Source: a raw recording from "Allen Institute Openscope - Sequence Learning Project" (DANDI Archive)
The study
Head-fixed mice passively watched three 2 s greyscale natural movie clips (A, B, C) while two-photon microscopy imaged four visual cortical areas at two depths each. Random-order sessions came before and after training on the fixed sequence A-B-C. The project asks whether cortical neurons come to predict a learned sequence.

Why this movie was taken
It is one of many recordings, not chosen for what it shows: a random-order session after five recorded training sessions, 15 min in. Awake female mouse 703102, 148 days old, Cux2-CreERT2;Camk2a-tTA;Ai93(TITL-GCaMP6f); area PM, 181 µm deep. GCaMP6f in upper-layer excitatory neurons brightens when a cell fires. Left: fluorescence, fixed contrast. Right: dF/F against each pixel's clip median, black 0%, white +148%; flickering speckle is noise. 142 frames, about 0.42 s apart, each averaging 4 raw frames; motion-corrected, cropped, shrunk and smoothed. Pixels 1.18 µm. Running speed 0 throughout. Onsets (s): A -1.2, 2.8, 6.8, 30.8, 32.8, 40.9, 42.9, 48.9, 50.9; B 8.8, 34.8, 38.9, 58.9; C 0.8, 4.8, 10.8, 14.8, 16.8, 28.8, 36.9, 44.9, 54.9; grey 12.8, 18.8-26.8 (five in a row), 46.9, 52.9, 56.9.

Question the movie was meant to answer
Which cells, if any, change brightness, when, and is there any relation to the clips or grey screen?

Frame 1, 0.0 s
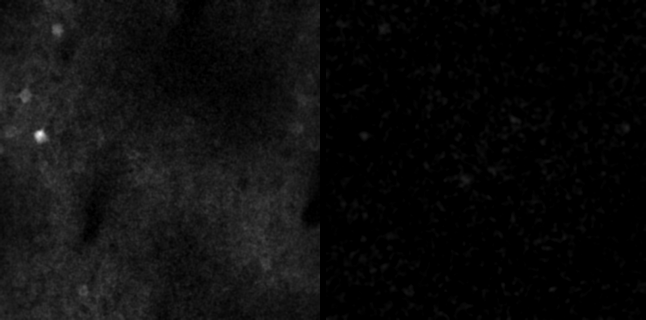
This is layer 2/3 of area PM, a higher visual area, in an awake, stationary mouse. Excitatory neurons here combine input from V1, thalamus and other cortical areas with local recurrent excitation and inhibition. When one fires, calcium enters through voltage-gated channels and GCaMP6f brightens, then fades over several hundred milliseconds as calcium is cleared. At 0.42 s per frame, the movie can show bursts but not individual spikes. In other work, upper-layer neurons fire sparsely, so most should be silent at any moment. After training on A-B-C, the random order tests whether cells follow clip content, respond to grey, or carry a trace of the learned sequence.

Clip A has been playing for 1.2 s, and the population is close to baseline. A few somata stand out from the diffuse neuropil, the mesh of labelled dendrites and axons, while dark elongated gaps are probably blood vessels, which lack the indicator. The brightest soma is only slightly above its own median in dF/F, so its glow is mostly steady: high resting calcium, strong expression or, as a guess, a nucleus filled with indicator. A couple of other somata are faintly raised, barely above noise, so no cell shows a convincing response to A yet.

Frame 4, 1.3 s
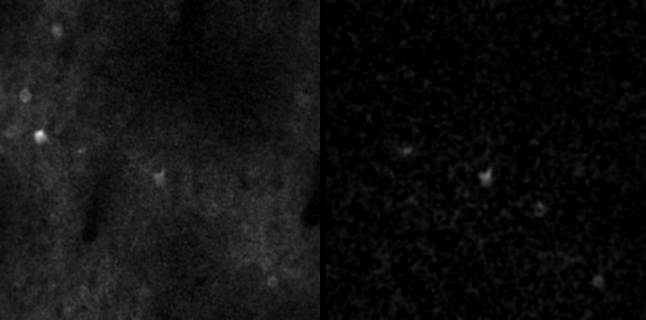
The active set of neurons has turned over as clip A gave way to C at 0.8 s. Late in A, one soma toward the right side of the field and another at the lower edge brightened together, then dimmed within about 0.4 s, as expected when a short burst ends and calcium is cleared. By 0.5 s into C both are near baseline, and a different group is up: a central soma, clearly above noise, with short stubs that are probably proximal dendrites, plus two weaker cells. One of these is a ring, because GCaMP fills its cytoplasm but not its nucleus. A small spot near the left-hand vessel may be a dendrite or the edge of an out-of-plane cell.

The timing fits a visual response to C's opening, but one presentation cannot separate this from spontaneous firing. The steadily bright soma barely changes, and most neurons stay silent, so activity is sparse.

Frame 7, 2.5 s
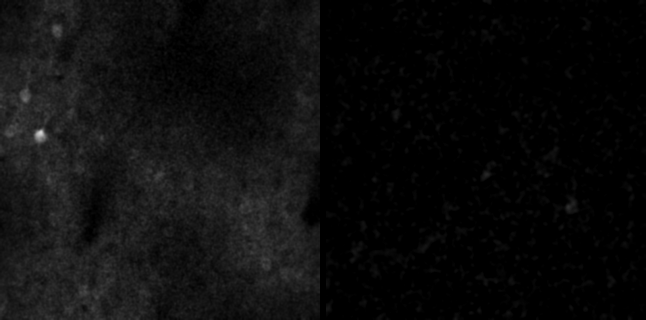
Through the rest of clip C, PM neurons fire in a brief relay rather than holding a sustained response, and by 2.5 s, still 0.3 s before C ends, the population is nearly back to baseline. The central soma stays up at 1.7 s, longer than the ring-shaped and lower-right cells, which have already faded; it probably fired again or more strongly. By then three others have brightened: one at the right-hand edge, one in the dim upper region and one below the central cell. The upper cell outlasts the other two, and at 2.1 s a soma left of centre, silent until then, joins it for a single frame. At 2.5 s only a faint trace of the central cell and one weak new cell remain.

Staggered firing like this could mean that each cell prefers a different moment of the natural movie, as visual neurons do in other work, but spontaneous activity would look the same. C's repeat at 4.8 s will test whether the same cells return in order.

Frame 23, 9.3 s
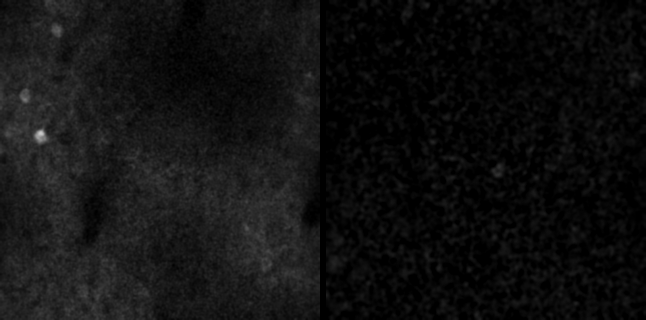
PM's sparse firing gives its first hints of clip-locked repetition. The second A opens with an upper-right and a lower-left soma firing together at 3.4 s, 0.6 s in, and a lower-right soma follows at 3.8 s. At 4.6 s, 1.8 s in, the right-hand and lower-edge pair that fired late in the previous A is bright again, with a cell at the top edge and, more weakly, the left-of-centre soma seen late in C.

C's repeat is weaker but keeps the order. At 5.5 s, 0.7 s in, the central soma and the spot near the left-hand vessel rise faintly; the dim-upper cell follows at 5.9 s and the left-of-centre cell at 6.3 s. As C gives way to A, two lower-right somata and a small upper-left structure fire at 6.7 s; one of these somata, ring-shaped, is still bright at 7.2 s, so it need not be responding to A.

In the third A the upper-right cell is only weakly raised, and the late pair returns at 8.4 s, 1.6 s in, as in both earlier As. In B, only a faint near-central soma appears by 9.3 s.

Each cell being driven by a particular moment of a clip, with variable strength, fits this better than chance, although repeats are still few.

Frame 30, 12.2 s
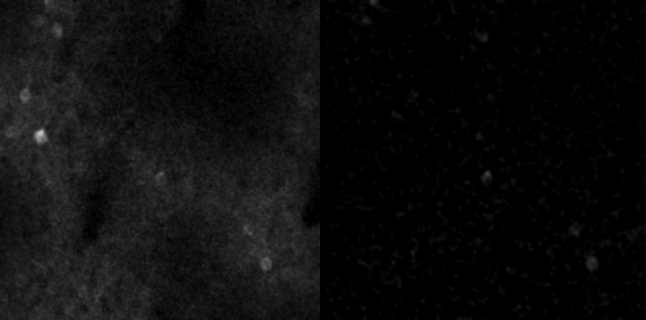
PM's relay continues through B into C, and the third C strengthens the evidence for clip-locked firing. In B, a ring-shaped soma right of centre brightens from 9.7 to 10.1 s, joined by an upper-left cell; a close neighbour and a lower-left cell peak slightly later, at 10.5 s, as if they follow a later moment of the clip. The weak near-central cell from early B is rising again by then and peaks at 10.9 s. That is only 0.1 s into C, so its firing belongs to the end of B rather than to C.

At 11.4 s, 0.6 s into C, the central soma fires strongly, with a faint strand extending from it that is probably a dendrite. It is the cell that responded at this phase of the first C and, weakly, of the second, and its signal fades over about 0.8 s as calcium is cleared. The dim-upper soma follows at 1.0 s, close to its phase in both earlier Cs.

The match is partial: the right-edge cell and the spot near the left vessel, seen in the first C, stay silent. Late in this C a lower-right soma rises at 1.4 s; it is one of the two that fired as the second C ended. Drive by C with variable responses explains this better than chance.

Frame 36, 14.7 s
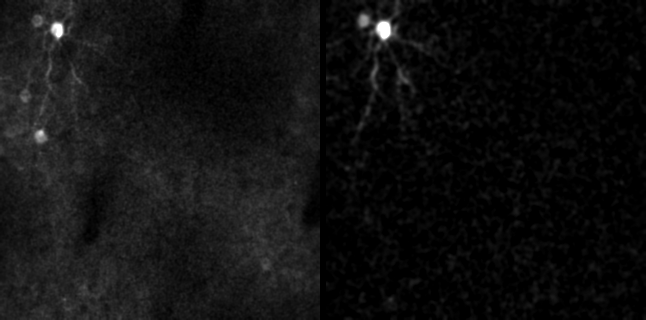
The switch to grey at 12.8 s does not silence PM; the strongest firing so far comes during it. As C ends, one lower-right soma brightens, and the cell below it, already up at 12.2 s, nearly fades and then fires strongly at 13.0 s, only 0.2 s into grey, decaying over about a second as calcium is cleared. The same two cells fired together when the second C gave way to A, so the end of C explains them better than grey does.

An upper-left neuron then fires in at least two bouts: it rises at 13.5 s with its dendrites faintly lit, partly recovers by 13.9 s, then climbs through 14.3 s to far above baseline at 14.7 s, as if calcium from successive spikes is adding up. Several dendrites light up with its soma, probably because spikes travel back into them and open calcium channels. An adjacent soma rises from 13.9 s and stays up, perhaps through shared input.

This bursting could be a response to grey or to C's offset, or spontaneous; a trace of the learned sequence is only a guess. The strong rise precedes the next C at 14.8 s, so that clip did not evoke it. The grey run from 18.8 s will test this.

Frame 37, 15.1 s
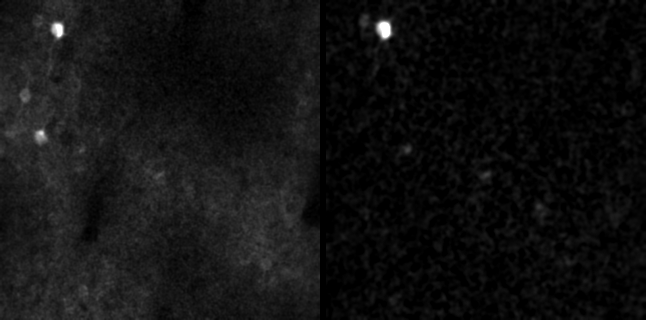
The upper-left neuron's burst is ending, and calcium is leaving its dendrites faster than its cell body. In 0.4 s the branches have dropped almost to baseline, with only a faint proximal stretch left, while the soma is still above the top of the dF/F scale, which would hide a partial decline. Thin dendrites have more membrane per volume, so pumps clear them sooner; the soma, with its larger calcium load, lags. This suggests that firing has stopped or slowed, although a few more spikes could also be keeping the soma up. Its neighbour has faded too, so whatever drove both cells was probably brief.

Clip C began 0.3 s ago. Two weak spots have appeared, one left of centre near the vessel and one near the centre, with a fainter one to the right. The central one is the soma active early in all three previous Cs, and the spot near the vessel was active early in the first two. At this amplitude, they are only the start of a response, if they are one.

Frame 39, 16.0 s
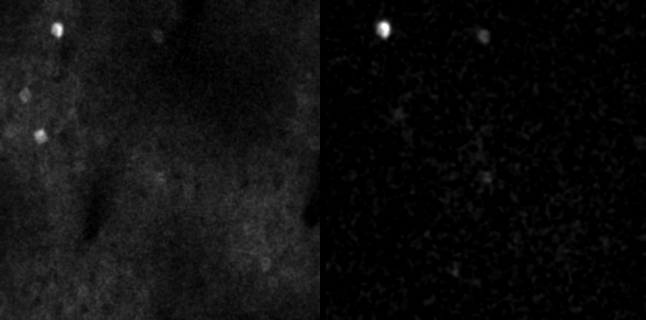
The fourth clip C recruits PM neurons in a familiar order, which strengthens the case for visual drive. The central neuron, only a weak spot at 15.1 s, peaks at 15.6 s, 0.8 s into C, and has largely faded by 16.0 s. As it fades, a soma in the dim upper region goes from barely detectable to clearly active at 1.2 s. The same dim-upper cell has now risen about 1 s into all four Cs, and the central cell has come just before it each time. Each neuron may respond to a different moment of the clip. Strength still varies: the central response is weaker than in the third C and stronger than in the second.

The upper-left soma is still bright, but its saturated area has shrunk and its dendrites are dark, with no sign of a new rise. That favours slow clearance of a large calcium load over continued strong firing. The left-of-centre spot near the vessel has also faded.

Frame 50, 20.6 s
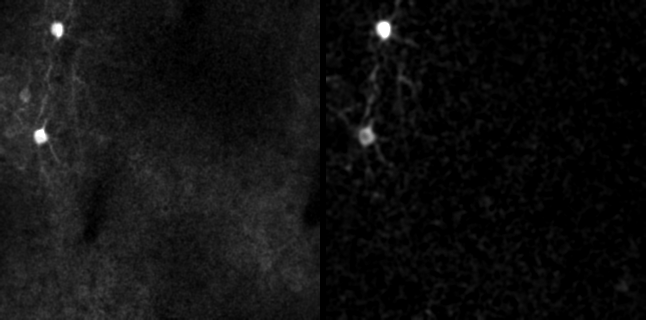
Grey again coincides with strong firing in the upper-left neuron. It fades until 19.4 s, is rising by 19.8 s and lights its dendrites at 20.6 s, 1.8 s into grey, close to the phase of its first grey burst. Both greys followed C, so grey and C's offset remain inseparable; chance also remains possible. The preceding fade was smooth, with a time constant of 2-3 s and dark dendrites. That is slow for GCaMP6f and for other cells here, so either a heavy somatic calcium load was clearing slowly or weak firing tapered off.

The steadily bright soma below it fires too from 20.2 s, with its own dendrites lit by 20.6 s. Its dF/F is ring-shaped: calcium may reach the nucleus late, and indicator already filling the nucleus would dilute the relative rise there.

The fifth C strengthens the case for visual drive: at 17.7 s, 0.9 s in, the central, dim-upper, right-edge and below-centre neurons are active together, the group seen at this phase of the first C. The left-of-centre cell follows by 18.5 s, again late in C. A lower-right soma fired strongly at 16.8 s as the fourth C ended, as it had at the end of the second and third.

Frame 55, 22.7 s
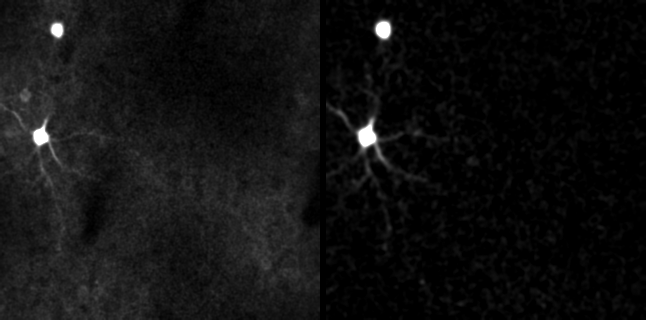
During unbroken grey, strong firing shifts from the upper-left neuron to the steadily bright cell below it. The upper-left neuron's dendrites dim at 21.0 s, relight at 21.5 s and are dark again by 22.3 s. Its branches empty within about 0.4 s, so relighting marks a fresh burst, while its soma stays saturated and cannot show when firing stops.

The lower neuron, only moderately raised at 21.5 s, bursts by 21.9 s, lighting branches all around its soma. They fall nearly dark at 22.3 s, then relight at 22.7 s as it fires again. Spikes invading the dendrites probably explain this whole-arbor signal. A third soma between them flashes at 21.0 s, and a lower-right soma is up at 21.5-21.9 s.

The nominal grey onset at 20.8 s brings no image change, and bursts persist almost 4 s after C. This weakens a simple offset response; prolonged grey activity or spontaneous, perhaps recurrently driven, bursting fits better.

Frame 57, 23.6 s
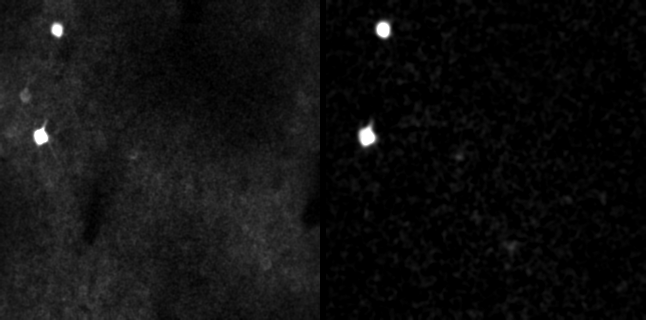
The lower of the two strongly active neurons stops bursting, or nearly so, and its dendrites clear calcium from the tips inward. At 23.1 s the finer, distal branches have almost vanished and only short proximal stretches remain; by 23.6 s just one thick stub is left on a still-saturated soma. That order fits surface-to-volume clearance, with thin processes emptying first. Without another relighting, its two volleys at 21.9 and 22.7 s look like discrete bursts rather than continuous firing. The upper-left neuron's dendrites also stay dark, so its bright soma probably reflects mostly lingering calcium, though low-rate firing cannot be excluded.

Elsewhere PM is nearly silent. A lower-right cell or dendrite is weakly raised in two successive frames, and a small left-of-centre spot appears only at 23.6 s, barely above noise. The nominal grey onset at 22.8 s recruits no strong new response. Bursting therefore stops while the screen stays grey, so constant grey alone does not set its timing; intrinsic or network activity is a likelier guess.

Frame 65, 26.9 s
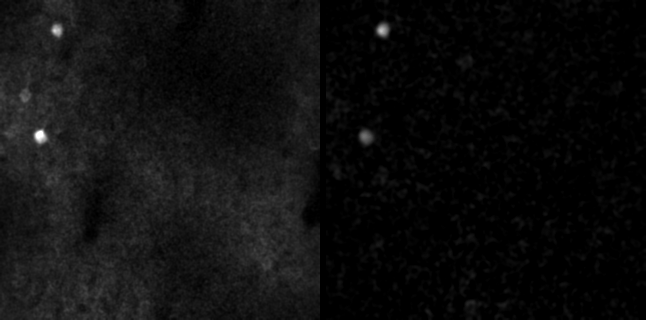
Both strongly active neurons are recovering, with no sign of another burst in sustained grey. The lower one loses its last proximal dendritic stretch by 24.8 s, when its soma also drops below the top of the dF/F scale. The upper-left soma follows later, and both then dim smoothly to 26.9 s, still above baseline more than four seconds after their last visible dendritic relighting. Both tails fall with a time constant of about 2 s, close to that of the upper cell's earlier fade. Such similar, smooth tails with dark dendrites suggest slow clearance of a heavy calcium load, perhaps with nuclear calcium lagging; slowly declining firing remains possible.

Sparse activity continues elsewhere. A weak lower-right soma is raised at 24.0 and 24.8 s, and a small process or out-of-plane cell near the left edge lights at 24.8 s and fades within about a second. A lower-edge cell appears at 26.5 s and is nearly gone one frame later. With the image unchanged, these events are probably spontaneous. They show that single chance events can mimic a weak clip response, but none of these cells belongs to the groups that recurred in C or A.

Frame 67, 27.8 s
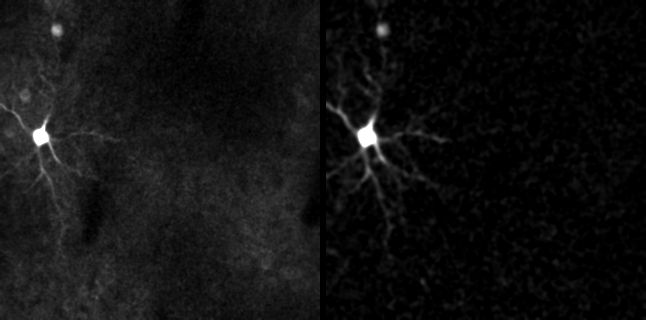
The lower of the two strongly active neurons bursts again nine seconds into uninterrupted grey, and this time it fires alone. Its soma rises sharply from the recovery tail at 27.3 s, with only short proximal dendrites lit, and by 27.8 s it is saturated and nearly its whole visible arbor is bright. Backpropagating spikes take only milliseconds to spread, so this outward filling over 0.4 s is not one spike travelling; more likely, calcium from successive spikes is adding up until the thin branches rise above noise.

The upper-left soma just keeps dimming, so these neurons need not share the drive for each burst. The contrast between this abrupt rise and the earlier smooth decline also supports slow clearance as the main cause of the tails.

The burst follows the nominal grey onset at 26.8 s, which changes nothing on screen, and precedes C by about a second. Spontaneous intrinsic or network drive is the likeliest source; expectation of the next clip is only a guess. Elsewhere PM is nearly silent.

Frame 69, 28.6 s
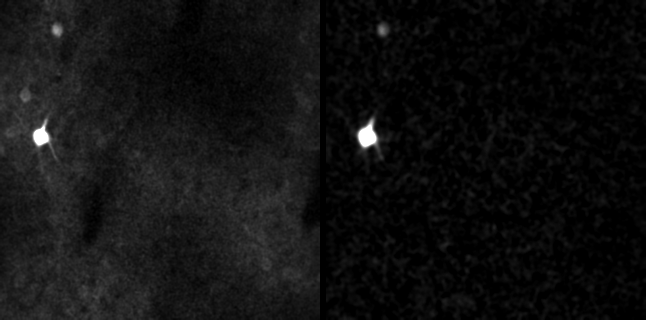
The lower neuron's burst ends while the screen is still grey, and calcium again clears from its thin dendrites first. At 28.2 s the finest tips have faded, but the proximal and middle stretches are still lit. By 28.6 s nearly the whole arbor is dark, leaving one thick primary dendrite and a short stretch of another on a saturated soma. A stout branch running to the left edge outlasts thinner ones at similar distances, so dendrite calibre probably matters as well as distance from the soma.

Clearance starts a little more slowly than after the 22.7 s volley, when only short proximal stretches remained one frame later. A few more spikes after 27.8 s, or a larger calcium load, could explain this.

The upper-left soma keeps dimming and no other cell rises clearly. With C due in 0.2 s, PM shows no visible build-up of activity, which gives no support to the guess that this burst reflected expectation.

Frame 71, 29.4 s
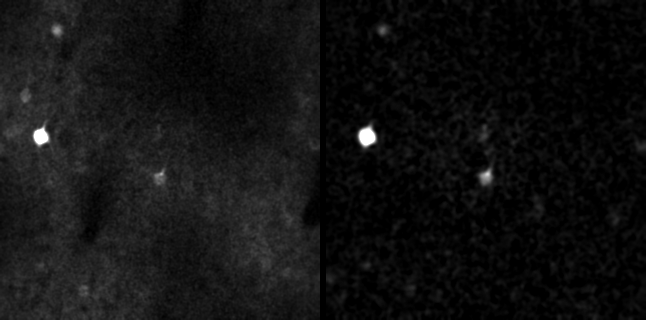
Clip C's return after ten seconds of grey recruits the central neuron again, the clearest sign so far that the clip itself drives this cell. At 29.0 s, 0.2 s into C, the cell is still silent; by 29.4 s its soma is well above noise, its strongest response yet, with a short process that is probably a proximal dendrite. The same neuron has now fired within the first second of all six Cs, only weakly in the second, and it did not fire during the long grey. Because grey rather than B came before this C, the response does not need the trained predecessor, so feedforward drive by early clip content is simpler than prediction. A general response to any image after grey is unlikely, because the cell has stayed silent in A and B.

A right-edge cell seen in earlier Cs is faintly up too, with signals just above the central soma and at the lower edge barely over noise. The strongly bursting neuron ignores C's onset: its last dendritic stub shrinks without relighting, which fits drive independent of the clip.

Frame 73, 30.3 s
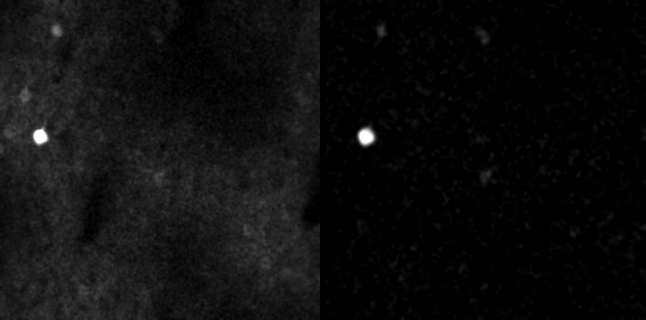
PM's response to clip C now hands on from the central neuron to the dim-upper one, repeating the familiar order after ten seconds of grey. By 29.9 s, 1.1 s into C, the central soma has lost most of its signal and the dim-upper soma has risen from background as a clear ring, as expected of GCaMP confined to cytoplasm; by 30.3 s both are only faintly raised.

A cell in that region has now brightened 0.9-1.2 s into all six Cs, whether A, B, C or grey came before. Drive by a particular moment of the clip explains this best, and the delay argues against a general response to any image after grey. The trained predecessor is evidently not required, although it could still alter response strength.

The strongly bursting neuron has lost its last dendritic stub while its soma remains saturated, and the upper-left soma is nearly at baseline. Neither fires visibly to C.

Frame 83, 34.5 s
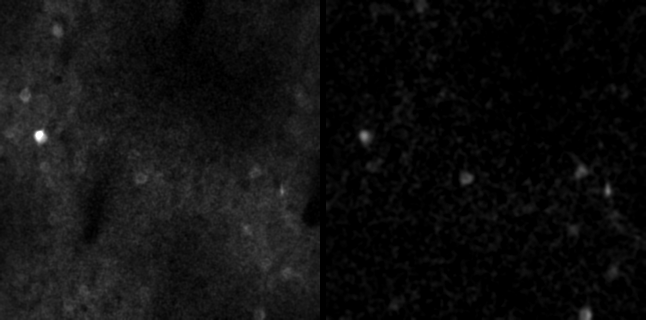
Two back-to-back presentations of clip A recruit the same PM neurons in the same order, so A, like C, drives its own relay. Early in the first A, a soma near the upper right edge and another at the lower left rise together, already visible at 0.3 s and stronger at 0.8 s. By 1.6 s they have faded, replaced by a ring-shaped left-of-centre cell and weaker right-hand and lower-edge somata. In the second A the early pair returns at 0.4 s, is fading by 0.9 s, and the same trio follows at 1.7 s.

The right-hand and lower-edge cells are the pair that fired late in all three earlier As, and the early pair had fired together near the start of the A at 2.8 s, which makes chance unlikely. Similar timing after C and after A favours drive by moments within the clip over sequence prediction. Amplitudes still vary: the ring-shaped cell is weaker the second time, the lower-edge cell stronger, so simple adaptation across the group does not explain it.

The bursting neuron dims smoothly through both clips, again fitting slow calcium clearance.

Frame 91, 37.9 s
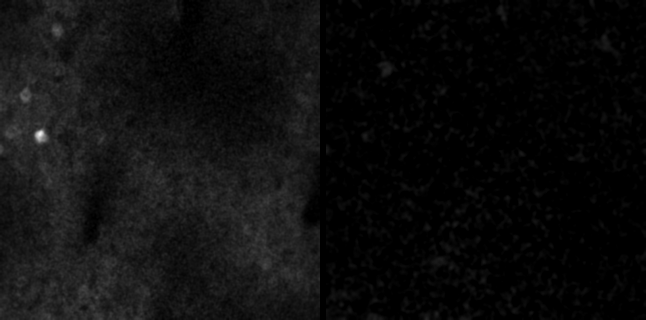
PM's response to clip C fails here: in the seventh C, at 0.5 and 1.0 s, the central, dim-upper, right-edge and vessel-side cells are all near baseline, where most of them fired in earlier Cs. The whole early group drops out together, so a shared change in network state, inhibition or gaze explains this better than independent failures. This C completes the trained order A-B-C, as the third did, yet the central cell fired strongly then. The trained context therefore neither consistently boosts nor suppresses it.

The late-A group faded within 0.4 s as B began. A lower-right soma rises at 0.5 s into B, and at 1.0 s the ring-shaped soma right of centre joins it weakly, at its phase in the first B. Its close neighbour and the upper-left cell from that B are silent, so the B group returns only in part. At 1.8 s a lower-left soma fires alone; it is a different cell from the lower-left one late in the first B, about 30 µm away.

The bursting neuron reaches near-baseline about ten seconds after its last burst without relighting its dendrites, as slow clearance predicts.

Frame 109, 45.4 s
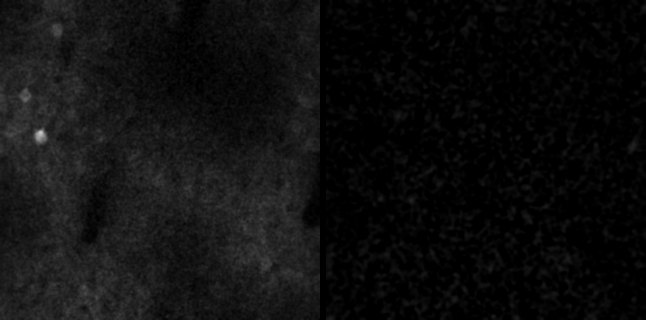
Clip B recruits its group of PM neurons without its trained predecessor. At 1.1 s into the third B the ring-shaped soma right of centre and the upper-left soma fire strongly, as at this phase of the first B. By 1.5 s the neighbour of the first joins, with a left-edge ring-shaped soma and the lower-left cell seen late in the first B. At 1.9 s the near-central cell that also closed the first B fires. The earlier Bs followed A, whereas this one follows C, so drive by B's own content is simpler than sequence prediction.

The A relay follows. In the first A the lower-left soma rises at 0.3 s, with its upper-right partner barely up, and the late trio returns: the left-of-centre ring at 1.2 s, all three by 1.6 s. In the next A the early pair fires at 0.4 s and the ring at 1.3 s, but the right-hand and lower-edge cells stay silent.

The seventh C never recovers its usual relay: at 1.4 s other cells fire instead, one just beside the central neuron. At 0.5 s into the eighth C, the central neuron is again silent. The strongly bursting neurons stay near baseline with dark dendrites.

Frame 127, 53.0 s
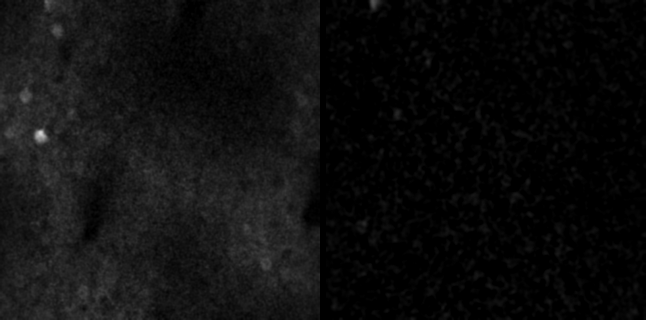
PM's bursting neuron fires again in grey, while clip A partly re-engages its group. In the eighth C the dim-upper cell rises weakly at 1.0 s, although the central cell stays silent. At 1.8 s the lower-right ring-shaped soma fires strongly and its lower neighbour follows as C ends, as at the end of earlier Cs. At 1.1 s into grey, the steadily bright neuron is active with its proximal dendrites lit. Its dendrites are dark by 49.2 s and its soma is near baseline by 50.5 s, far sooner than after its saturating bursts, so the length of the tail probably scales with calcium load. All its clear bursts so far begin in grey, so release from clip-driven inhibition is possible, though chance remains.

At 0.3 s into the next A, the upper-right and lower-left somata return weakly, and at 0.4 s into the second A both are up again, the lower-left one strongly. This strengthens the case for drive by A's opening. The late-A trio is missing from both, apart from a weak lower-edge rise, so parts of the relay fail separately. Late in the second A, at 1.7 s, the left-of-centre and top-edge cells fire together, as they did late in two earlier As.

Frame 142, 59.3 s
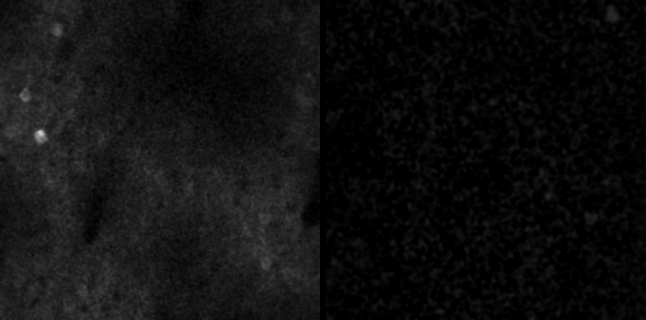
Clip C recruits its relay again. In the ninth C the central soma fires strongly at 55.5 s, 0.6 s in, together with the spot near the left vessel; the dim-upper cell follows at 1.1 s, and at 1.5 s the left-of-centre soma gives its strongest response of the recording, with faint proximal dendrites. The weak central signal then is the tail of its earlier response. The left-of-centre cell is not the upper-left burster, which stays near baseline; it has fired late in several Cs and As. So the order that failed in the seventh C and mostly in the eighth was not lost: its failure was temporary, as expected of a changing network state or gaze rather than of lost drive.

At 1.9 s into C a lower-right soma fires strongly with its lower neighbour, and both are fading 0.3 s into grey, when a right-edge cell is up. This pair has fired around the end of several Cs, whether grey or A followed, so C's last moments drive it better than grey does.

The steadily bright neuron shows no burst in either grey, arguing against reliable release by grey. Early in B, only a faint upper-right soma appears, as firing stays sparse.

